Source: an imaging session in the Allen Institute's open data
# A small eye movement can change which somatostatin cells answer a picture

A mouse is watching the same photograph flash again and again. One inhibitory neuron in its visual cortex answers every flash strongly, while a neighbour 100 µm away responds weakly. Then the eye jumps a few degrees and the two cells trade places. Half a minute later the eye jumps back, and they trade again. Nothing on the screen has changed.

Both are somatostatin (Sst) interneurons, a class often pictured as summing the activity around them and returning a broad blanket of inhibition. In this mouse they were far more particular. The picture largely decided which cells responded, the direction of gaze shifted the balance among them, and the animal's state set the overall strength. Many cells also needed to see a picture more than once before they answered it in full.

## The circuit and the experiment

Other work has established the basic wiring. Sst cells in the upper cortical layers mainly inhibit the dendrites of pyramidal cells. They are excited by pyramidal axons from as far as 450 µm away, through synapses that start weak and strengthen with repeated use (measured and reviewed in Hakim et al., 2018, eLife). They also exchange inhibition with a second class of interneuron, the VIP cells.

Here 22 Sst cells were imaged with the calcium indicator GCaMP6f, 275 µm deep in the primary visual cortex of one adult male mouse. Twelve were bright, unmistakable cell bodies. The rest were dim, and a few of those may be dendrites.

The mouse was head-fixed and free to run. For an hour, one of eight natural pictures flashed for 250 ms every 750 ms, and licking when the picture changed earned water. The pictures were familiar from 27 earlier sessions, but this was the first session in which flashes were occasionally left out. Five minutes of grey screen came before and after the task, and a short film ended the session.

The mouse ran about 70% of the time and was an impatient worker. It caught 75 of 199 changes but also licked on 14 of 30 sham changes. It did notice the pictures: while working, and when it had not just licked, it licked after 57% of changes and 24% of repeats.

Responses below are percentage rises in fluorescence, after removing the surrounding glow and the tail of the previous flash. A trace of screen light reached the microscope exactly as each picture came on and went off, which confirmed the timing. Pictures are lettered A to H, from most to least effective. Eye angles rest on an assumed eye size and are approximate.

## A few degrees of gaze reshape the response

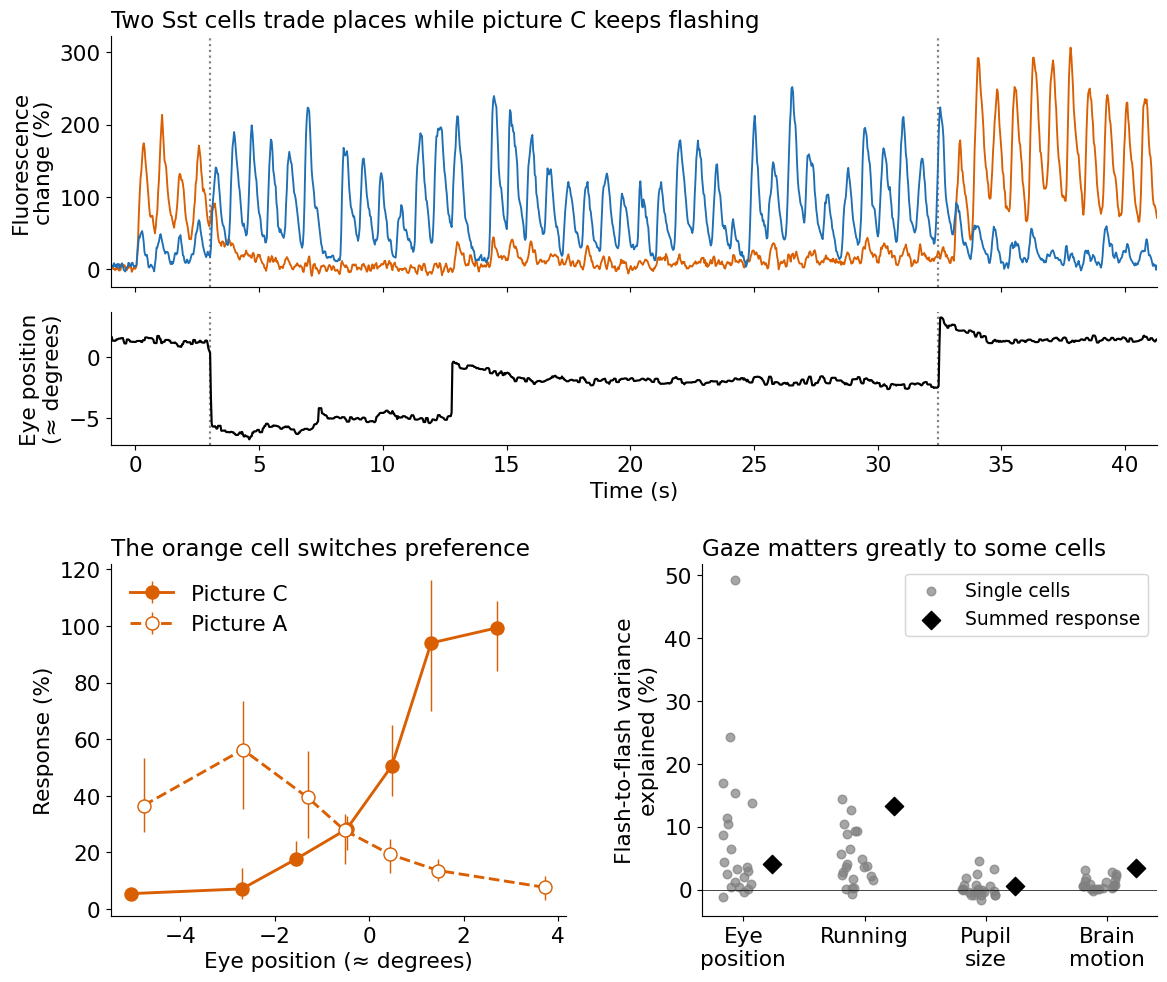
The eye made about nine quick jumps a minute, typically of about 5 degrees, and held its new position in between. The traces above show the most striking example, from the third minute of the task. Across the hour, the cell drawn in orange gave a 10% response to picture C when the eye lay to one side of its usual position. With the eye about 5 degrees away on the other side, it gave 95%. Its blue neighbour went the opposite way, from 72% to 34%. For picture A the orange cell's own dependence reversed, falling from 44% to 12%. Its favourite picture therefore depended on where the mouse was looking.

That cell is the extreme case, but the effect was common. In 15 of 22 cells, eye position improved predictions of held-out responses beyond what running, pupil size, brain motion and elapsed time could supply. Of 57 pairings of a cell with a picture that drove it well, about 40 depended on gaze. The median difference between the two eye positions was 1.5-fold, and 19 pairings differed more than twofold. Gaze explained over a tenth of the flash-to-flash variance in seven cells, and 49% in the orange one. The median was a modest 3% for all cells and 9% for the bright ones.

The likely cause is the picture sliding across the retina. In six cells, a shift that strengthened the response to one picture weakened the response to another, which a simple signal of eye position would not do. Eye jumps in front of the grey screen moved average fluorescence by only 0.1%. Slow drift cannot explain it either. Across 92 eye jumps between identical flashes, the affected cells changed on the very next flash, by 16 percentage points on average, against 18 predicted from the rest of the session.

The two example cells look as if they inhibit each other, but there is no sign that they do. During running their responses to picture C were negatively correlated (−0.25), and this vanished (0.06) once gaze, state and time were allowed for.

The changes did not generally cancel across cells. The same 5-degree shift cut the summed response to pictures B, D and E by about 40% and raised the response to C by about 30%, while A and F held steady. For the four affected pictures, the surrounding mesh of Sst fibres moved the same way. Gaze explained 4% of the variance of the summed response, about as much as in the median cell, while running explained 13%.

Neighbouring cells look at nearly the same piece of the picture, which could explain the shared shifts. Where they part company, a plausible reading is that each Sst cell leans on a particular set of pyramidal inputs, which a small shift of an edge can switch on or off. Receptive fields were not mapped, so this remains an inference.

## Two of the eight pictures hardly recruit the cells

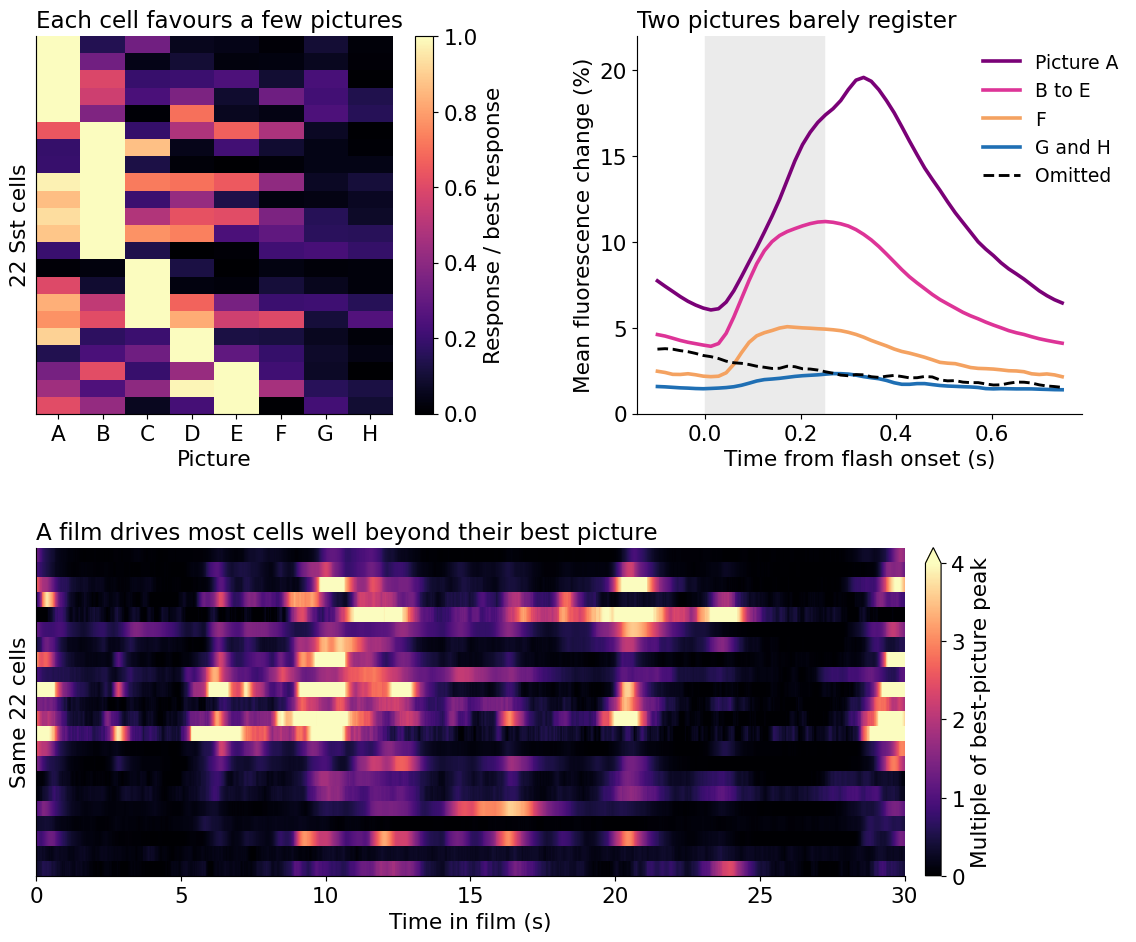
Twenty-one of the 22 cells responded clearly to at least one picture, typically reaching half their peak about 100 ms after onset. The median cell answered only two pictures with more than half of its best response. That best response had a median of 13% across all cells and 33% among the bright ones. Nearby cells were no more alike in their preferences than distant ones.

The preferences did not cover the set evenly. All 22 favourites fell among pictures A to E. The population response was 12.1% for A, between 5.6% and 8.7% for B to E, and 3.4% for F. For G and H it was only 1.6% and 0.8%, where an omitted flash gave 0.3%, and no cell reached 5%. The surrounding mesh of Sst fibres also responded least to these two, so the gap is unlikely to be an accident of which cells were sampled.

This patch of cortex thus passed between stretches of strong Sst activity and almost none, according to which picture was repeating. Performance did not follow. While working, the mouse caught 20 of 36 changes to G or H, and 42 of 86 changes to the five strong pictures.

Sst cells are known to answer gratings mainly at high contrast (Millman et al., 2020, eLife). The simplest guess is that G and H put little contrast on the part of the visual field that this patch serves. The pictures themselves were not available to check.

## A film drives most cells beyond their best picture

The bottom panel above shows the same cells during a 30-second film, played ten times. Twenty-one followed it reliably, with a median correlation of 0.92 between the averages of odd and even showings. Twenty peaked higher than they did for their best picture during running, and the median cell peaked 2.9 times as high. Ten seconds into the film, 13 were above half of their own maximum at once.

No cell was unresponsive to everything. The one cell that barely answered any picture reached 46% in the film. The one cell that ignored the film responded clearly to pictures. Cells are found by their fluorescence and activity, however, so entirely silent ones could have been missed.

Part of the film's advantage seems to lie in duration. In the median cell, the steepest quarter-second rise during the film was only about 1.1 times that for the best picture, though in eight cells it was more than double. Calcium probably went on climbing because the drive continued. Sustained input suits synapses that strengthen with use, but the indicator also accumulates signal, so three times the peak need not mean three times the firing rate. The pupil was also about 20% wider during the film, and arousal or novelty may have contributed.

## Running and arousal set the strength

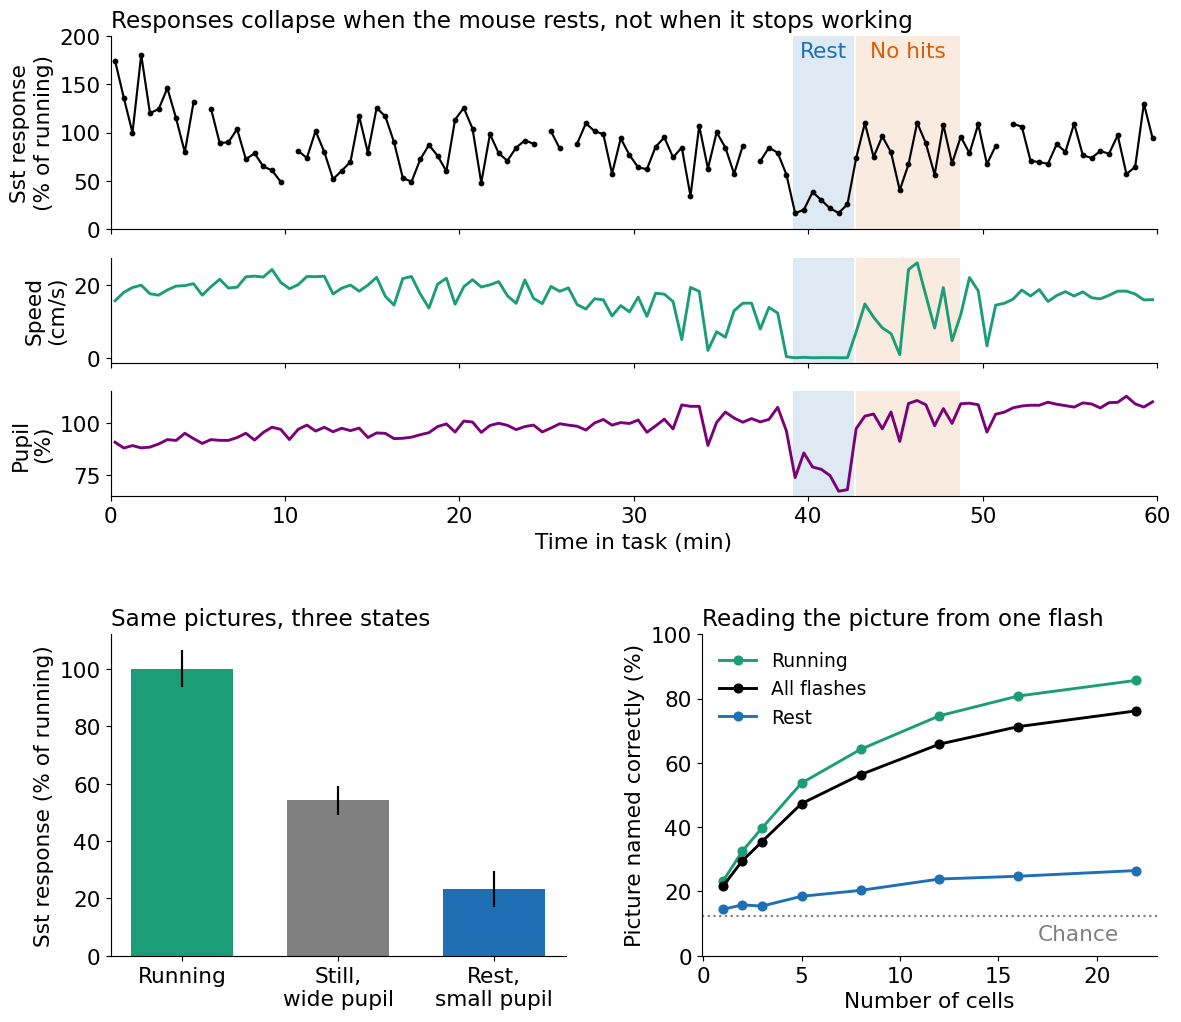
For the six effective pictures, responses while the mouse stood still with a wide pupil were 55% of those during running (95% interval 49–59%). Licking was not the cause, since still periods without licks gave 58%. Responses grew with speed up to roughly 10–20 cm/s and then levelled off.

About 39 minutes into the task the mouse rested for three and a half minutes, stirring only for one reward and a minute of licking. Its pupil shrank to 73% of its running diameter. Responses fell to 23% of their running size, and all 22 cells were affected. The cells had not slipped out of focus, because their resting brightness stayed within about 2%. Within 15 seconds of the mouse running again, responses were back to 83%. This was a single episode, in which the eyelids narrowed as well as the pupil, so some of the loss could have begun in the eye.

The next six minutes separated arousal from work. The mouse ran on and off with a wide pupil but missed all 35 changes. Its Sst responses during running were undiminished, at 113% of the session's running average (interval 96–128%). These cells followed movement and arousal, whether or not the mouse was playing the game.

Running alone did not excite them. In front of the grey screen they were nearly silent, and running altered their average fluorescence by less than 0.2%, although it still moved the brain. Running therefore amplified visual responses without adding a detectable signal of its own.

Stronger Sst responses during running are well documented (Pakan et al., 2016, eLife; Dipoppa et al., 2018, Neuron). They contradict the simplest account, in which running makes VIP cells shut Sst cells down. The probable explanation is that extra excitation from visually driven pyramidal cells outweighs that inhibition. Dipoppa and colleagues also found that running raised Sst activity on a grey screen. That was not seen here, though sparse firing could have escaped detection.

## A handful of inhibitory cells can name the picture

The pattern across all 22 cells identified the picture on 76% of single held-out flashes, where chance is 12.5%. One randomly chosen cell gave 22%, five gave 47%, eight gave 56% and twelve gave 66%. The summed response gave only 31%, so most of the information lay in which cells were active. Stray screen light was not the source, because activity measured after the picture had gone still gave 73%.

The code was only as good as the animal's state. Accuracy was 86% during running, including the stretch in which the mouse missed every change. It was 66% in alert pauses and 27% during the rest, or 41% with a readout fitted to still periods.

Given the picture, the cells also reported where the eye pointed. Estimated and true positions correlated at 0.7 to 0.8 for pictures A and C, at 0.2 to 0.6 for five others and at only 0.09 for the ineffective picture H, as expected if the gaze signal is visual in origin. The cells separated running from standing with a score of 0.89, where 0.5 is chance and 1 is perfect. They said little about whether a change would be caught. That score was 0.62, lower than the 0.72 given by running speed alone, and it fell to 0.56 once speed was allowed for. These cells appear to carry the retinal image scaled by state. There was little evidence of the decision, though so erratic a worker makes that a weak test.

## Many cells answer a new picture weakly at first

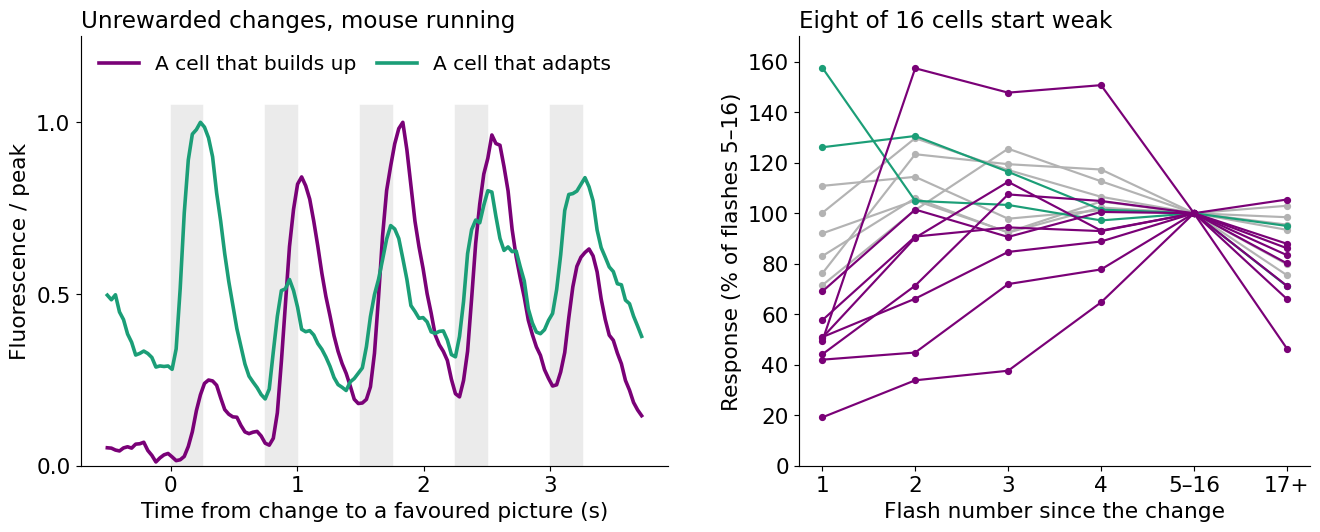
Most visual neurons respond best when a stimulus is new. The summed Sst response showed no clear advantage of this kind. The first flash after a change gave 93% of the response to flashes 5 to 16 (interval 83–104%), after allowing for running, pupil size and licking, though the value moves by a tenth or more with how the response is measured.

That average hid opposite behaviours. Of 16 well-driven cells, eight gave a reliably weak first response, with a median of 50% of their later level. They reached 81% on the second flash and 93% on the third, and the slowest needed more than four. Two cells, one of them possibly a dendrite, did the reverse, starting at 126% and 158%. Each cell's tendency repeated across separate halves of the changes (correlation 0.70). The more selective a cell was, the weaker its start (rank correlation −0.75).

Stopping to drink does not explain the weak start. It was the same, 49%, on unrewarded changes when the mouse was running and not licking. Nor is it likely to be just the indicator responding poorly from a low calcium level. After an omitted flash, when calcium had also fallen, the same eight cells gave 85%.

Strengthening synapses are one candidate mechanism. A selective cell would meet its favoured picture with inputs that have been idle, while a broadly tuned cell may already be primed by the previous picture. The build-up would have to survive half-second gaps, so a slower network process, or brief inhibition triggered by the change, is also possible. Other studies have found both depressing and sensitising adaptation among interneurons (Heintz et al., 2022, Nature Communications), and layer 4 Sst responses to familiar gratings that pull ahead of those to novel ones over a few seconds (Hayden et al., 2021, Journal of Neuroscience). One guess at the function is that some dendrites are spared inhibition for the first second of a new scene.

Slower adaptation was mild. Beyond the sixteenth flash of a picture, the summed response eased to 88%. Over the hour, responses during running began at 130% of their average in the first five minutes and then stayed between 87% and 110%, taken over stretches of about ten minutes. The cells that lost most also dimmed most at baseline, so that early fall may be partly optical. Picture preferences held steady, with a median correlation of 0.94 between the first and last 20 minutes.

## A missing flash evokes nothing

This was the mouse's first experience of gaps in a long-familiar rhythm, yet none of the 22 cells increased its activity across the 201 omissions. Fluorescence simply went on decaying, with no response at the expected time and no ramp towards the next flash. The first few omissions were no different.

In the same task, VIP cells ramp up during omissions of familiar pictures (Garrett et al., 2020, eLife), which might be expected to weaken the next Sst response. That response was indeed 86% of normal. But the estimate ranged from 75% to 99% depending on how lingering calcium was treated, so this session does not establish the effect. What it does show is that the rhythm alone could not activate these cells. They needed a picture.

## What this adds up to

In this one field of one mouse, Sst activity had a shared part and a private part. Running and arousal scaled the whole group over about a fourfold range of calcium response. Picture and gaze changed both the total and which cells supplied it, and the last few seconds of viewing favoured some cells over others. Some of what would pass for noise in a single cell was probably a precise response to a slightly different view.

Whether pyramidal cells feel that precision is unknown, since none were recorded. If inhibition follows these signals, even a dendrite that pools many Sst inputs would, for some pictures, lose a third or more of that inhibition with one small eye movement. A dendrite dominated by one or two of the most gaze-sensitive cells could have its inhibition switched almost on and off as the eye moves.

